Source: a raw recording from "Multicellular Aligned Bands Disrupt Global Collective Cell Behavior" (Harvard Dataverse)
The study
The authors confine primary pig aortic valve interstitial cells to circular collagen islands, nominally 400 µm across, microcontact-printed on polyacrylamide gels of about 20 kPa, and study how the cells organise and behave as a group. The cell type is inferred from the paper; the files are unlabelled.

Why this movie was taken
It is one of several islands imaged daily with calcium depleted by 1 mM EDTA, from 24 or 48 h after seeding. Calcium is needed for cadherin-based cell-cell adhesion. This island is in the 48 h group (read from the authors' slides; dose from the paper). EDTA is inferred to be added just after frame 2 and kept to the end, so frames 1 and 2 precede treatment. Single panel, 20x phase contrast, no fluorescent marker, 0.70 µm per pixel, field 694 µm. Four frames: culture day 1 (0.0 h, about 24 h after seeding), day 2 (23.9 h), day 3 (47.1 h) and day 4 (70.8 h). Single cells cannot be followed between frames. Frames are not registered; position, focus and optical contrast vary between visits. Images were binned, background-evened and given one fixed contrast.

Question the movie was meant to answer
How does the arrangement of cells on the island compare before and after calcium depletion?

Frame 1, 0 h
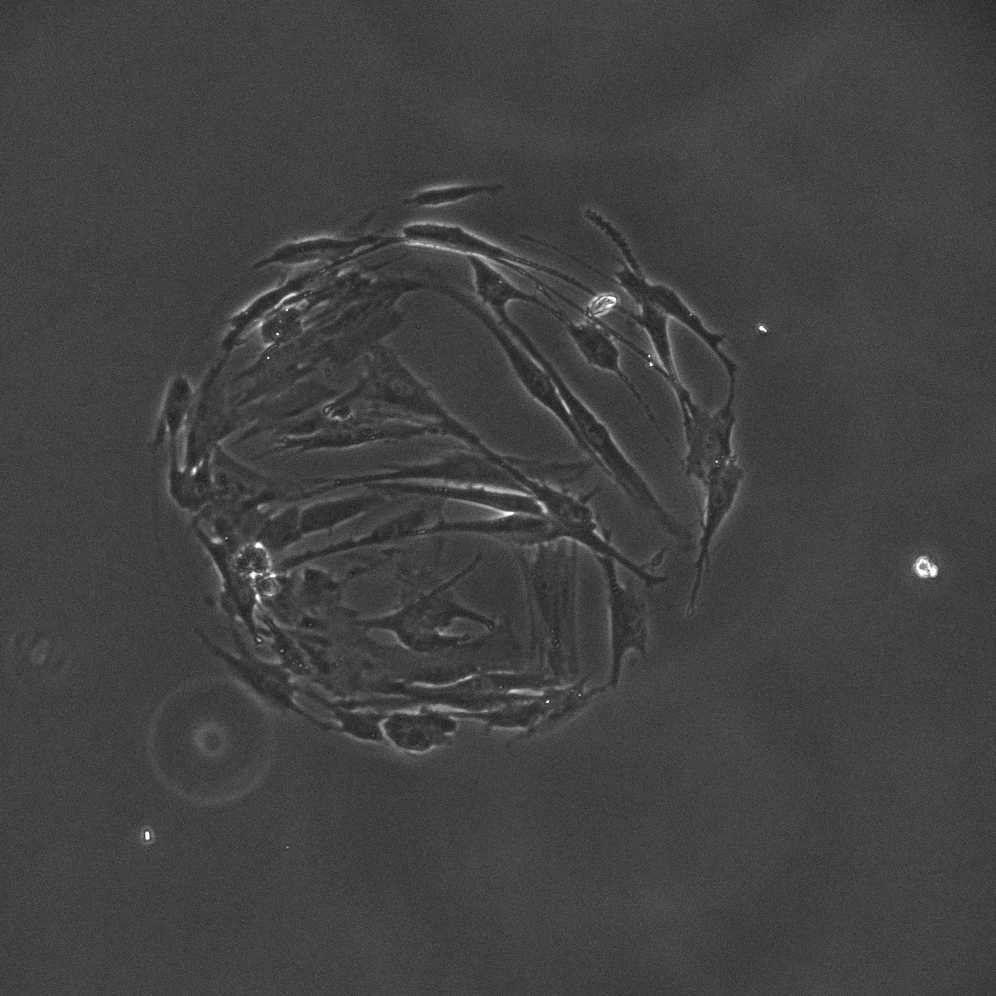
Valve interstitial cells are the fibroblast-like cells that maintain the aortic leaflet's matrix. They grip collagen mainly through integrins, pull on it with actomyosin, and can link to neighbours through cadherins, which need extracellular calcium. Here collagen confines them to a disc on a soft gel, so the boundary limits where they can spread, and they probably orient by a mix of edge guidance, contact with neighbours and shared tension. Removing calcium later should weaken cadherin links and so test how far the arrangement depends on them, although integrins also need divalent cations, so grip on the collagen could suffer too.

About a day after seeding, and before any EDTA, the cells have attached and spread but have not filled the island. Slender cells already curve along much of the rim, whereas interior cells cross it as chords in several directions, some meeting at their tips. Broad, thin cells on the left carry parallel striations, probably actin bundles under tension, and wide cell-free gaps remain toward the right. A few rounded, bright cells near the left rim may be dividing, dying or loosely attached. Alignment is therefore local, strongest at the boundary, with no common pattern across the island yet; phase contrast cannot show whether touching cells have formed cadherin junctions.

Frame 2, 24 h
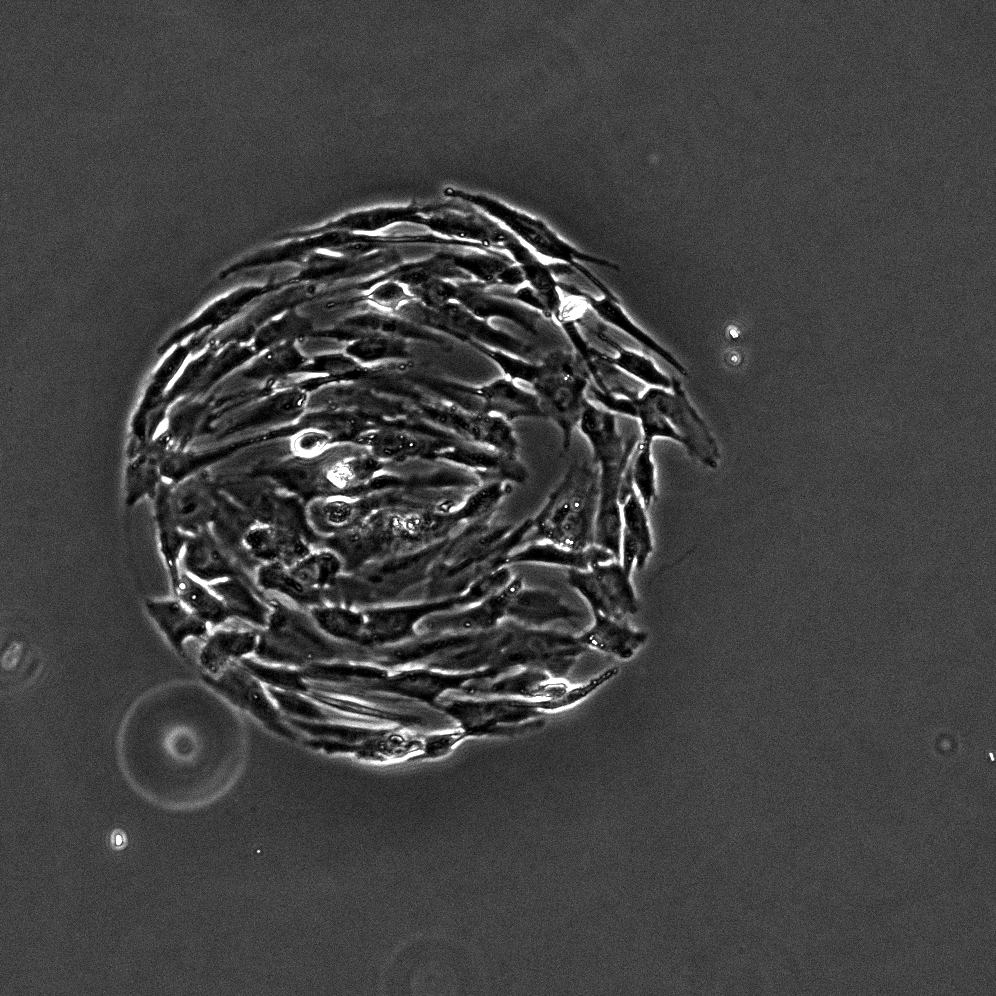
Over this untreated day the cells have become a crowded sheet, and the rim's circumferential order has extended inward. Where the first day had one loose band of edge cells, several layers of elongated cells now arc roughly parallel to the boundary, clearest along the top and bottom. The cells have closed most of the wide gaps, probably through division and further spreading. Crowding likely lets each aligned row steer the next, helped by shared tension and perhaps cadherin contacts.

The order is incomplete. Central cells still run mostly side to side instead of around the island, converging on a remaining gap right of centre, and a few cells at the lower left are blocky. The sheet has also given up ground: just below the middle of the right rim, where cells lined the margin at 0 h, its edge now lies about 30 µm further in, leaving a bare strip of the disc. Tension may have pulled these cells inward, or they may have migrated or detached. Several bright, rounded cells near the middle may be dividing, dying or lying on top. Stronger optical contrast here prevents judging cell thickness. This is the baseline for calcium removal, so neither its alignment nor its loose right edge can be an EDTA effect.

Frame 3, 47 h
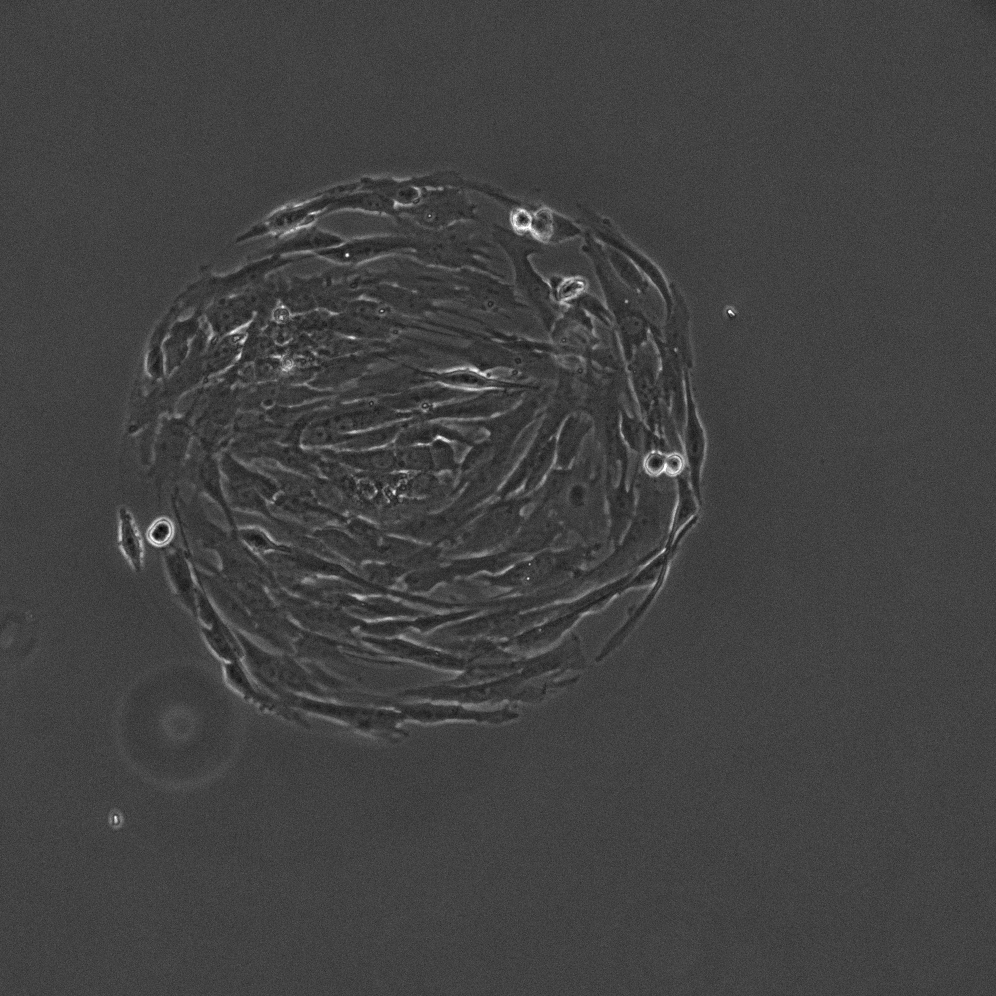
About 23 h into the inferred EDTA exposure, the cells still hold together as a spread sheet with its circumferential order. Long cells arc in parallel along the lower half and right rim. They have reoccupied the strip of right margin left bare the day before and covered most of the gap right of centre, where cells now curve around instead of leaving bare gel. Cells that weaken their contacts might be expected to withdraw; on this side they advanced. Central cells still run mainly side to side, so no full ring pattern has formed.

The cells have not rounded up en masse, so integrin grip on collagen evidently survives. Cadherin links may be weakened, but the sheet does not show how much: 1 mM EDTA may leave some free calcium, and established alignment could persist through edge guidance and crowding alone. Openings tens of micrometres long lie between rim cells along the top, upper right and lower right. The upper-right one lies where cells were packed a day earlier, so it could hint at loosening, but comparable gaps existed before treatment. A spindle-shaped and a round cell at the left margin lie beside a stretch of rim that was already uncovered, so they need not have broken away. Two pairs of round cells, at the right and upper-right rim, are probably dividing, although detachment is possible. Lower contrast prevents judging thinning or junction loss.

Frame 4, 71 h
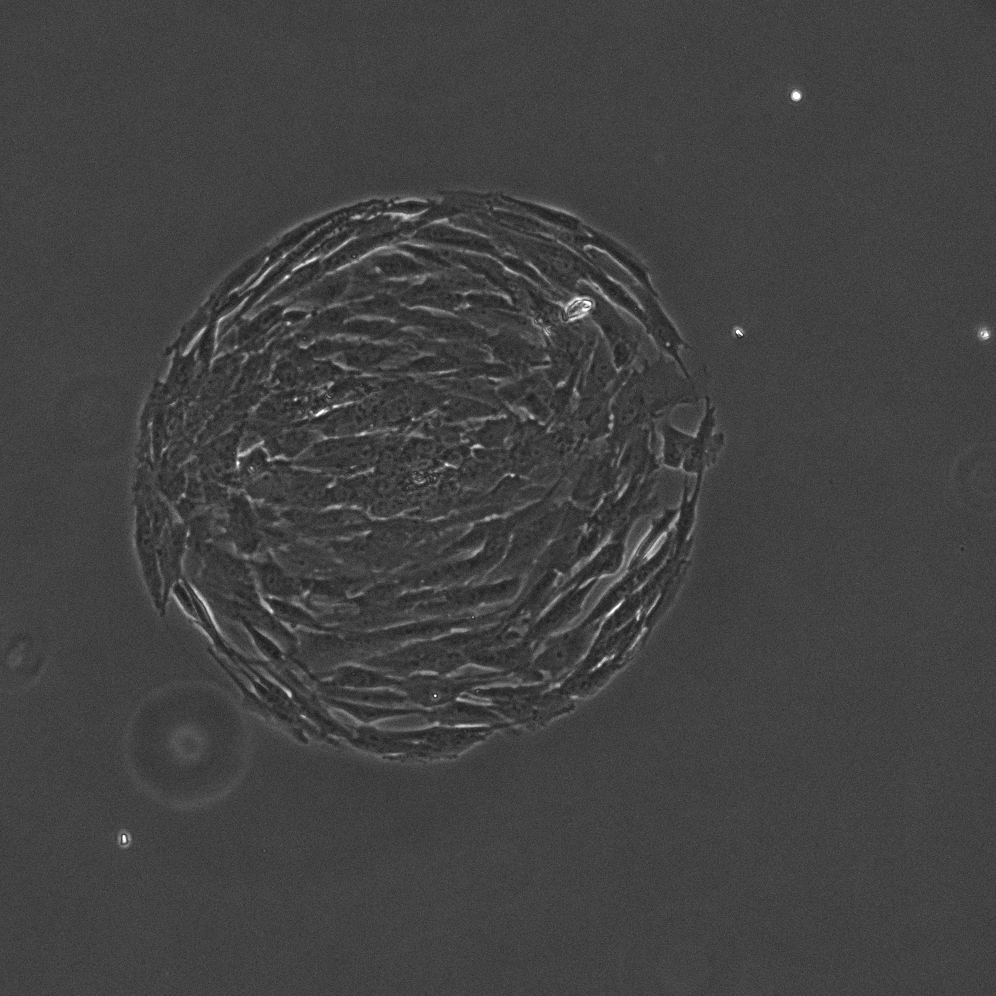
After about two days in the inferred EDTA exposure, the cells have packed the island more fully instead of dispersing. Elongated cells now form a rim band several rows deep, and most gaps along the top, upper right and lower right have closed, probably through proliferation and spreading; narrow slits remain between some lower rim rows. The sheet still spans the whole collagen disc, about 410 µm across as on the day before, so the cells have neither pulled inward en masse nor lost their grip.

Interior cells remain mostly side to side and are more uniformly parallel than before, arching above and below the centre and turning near the left and right flanks. Other spindle-shaped cells confined to discs form a similar pattern with two turning points (PMC8767198), through crowding and edge guidance, a plausible explanation here.

The right rim is the main exception: a few cells span small openings on thin processes, perhaps from local loss, pulling or weakened contacts. One opening lies where a round pair stood the day before, so that pair may have detached or moved away; the upper-right pair's site is covered by spread cells. This rim was also bare before EDTA. Overall, the pre-treatment arrangement persists and fills in, but without an untreated island or a cadherin marker, this cannot show that cadherins are dispensable.

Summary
Valve interstitial cells grip the collagen disc, probably through integrins, and spread until the boundary stops them. Edge guidance, crowding and shared tension probably then align them. At 0 h, slender cells curved along the rim while others crossed the interior in several directions, leaving wide gaps. By 24 h, still untreated, the cells formed a crowded sheet: several rows followed the rim, central cells ran mostly side to side toward a gap right of centre, and part of the right edge lay about 30 µm inside its 0 h position. At 47 h, about 23 h into the inferred EDTA exposure, the sheet remained spread and aligned, had reoccupied that margin and covered most of the central gap, although openings remained near the rim and a few cells were round. By 71 h, the cells had packed most of the disc, with a layered rim band around an interior still aligned side to side; the right rim held the clearest openings, with narrow slits between some lower rim rows. The population neither dispersed nor drew inward as a whole, so substantial grip on the collagen survived.

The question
Before calcium depletion, cells combined a circumferential rim with a mostly side-to-side interior (24 h, building on the sparse 0 h frame). After it, the same arrangement persisted and became more complete (47 and 71 h): on a scale where 1 is perfect alignment, circumferential order at the rim was 0.72 at 24 h, 0.88 at 47 h and 0.92 at 71 h, and order along one axis at the centre was 0.82, 0.79 and 0.95. EDTA therefore did not visibly dissolve the order on this island. Three other islands treated at 48 h also stayed together, one drawing in slightly. Two islands treated at 24 h instead thinned into separated spindle cells by about 47 h of exposure, yet those cells kept a similar rim-and-axis pattern. This suggests that the treatment can be effective, that a denser, older sheet withstands it better, and that alignment can outlast cohesion, although wells and starting density may also differ. The movie answers the descriptive comparison clearly for this island, but answers only partly what calcium depletion does: there is no matched untreated island, cadherin signal or free-calcium measurement. Continued filling could mask a modest loss of order, and daily frames could miss a transient disturbance.

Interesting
1. The interior keeps one main axis, with cells turning around one point on the left flank and one on the right. Both are present at 24 h, before EDTA, and persist at 47 and 71 h, roughly 0.4 to 0.75 of the radius from the centre. This fits a confined nematic pattern with two half-integer defects, as found for other spindle-shaped cells in discs (PMC8767198). Confidence is fairly high for the pattern, low for what sets it; orientation maps across many treated and untreated islands would test it.

2. Cells seem to become more numerous under EDTA: two pairs of round cells appear at 47 h, and the sheet is denser at 71 h. Proliferation may continue with weakened cadherin contacts. Confidence is moderate for crowding but low for division, since spreading also fills space and one pair's site is an opening at 71 h, so that pair may have detached. Nuclear counts, EdU labelling and hourly imaging would separate these.

3. The right rim is repeatedly weak: loosely packed at 0 h, partly bare at 24 h, reoccupied at 47 h, then holding openings spanned by thin processes at 71 h. Because cells had left this margin before treatment, EDTA need not be the cause; patchy collagen or locally high tension could be. Confidence is moderate that the weakness predates EDTA and low for its cause; collagen staining, traction mapping and untreated islands would help.

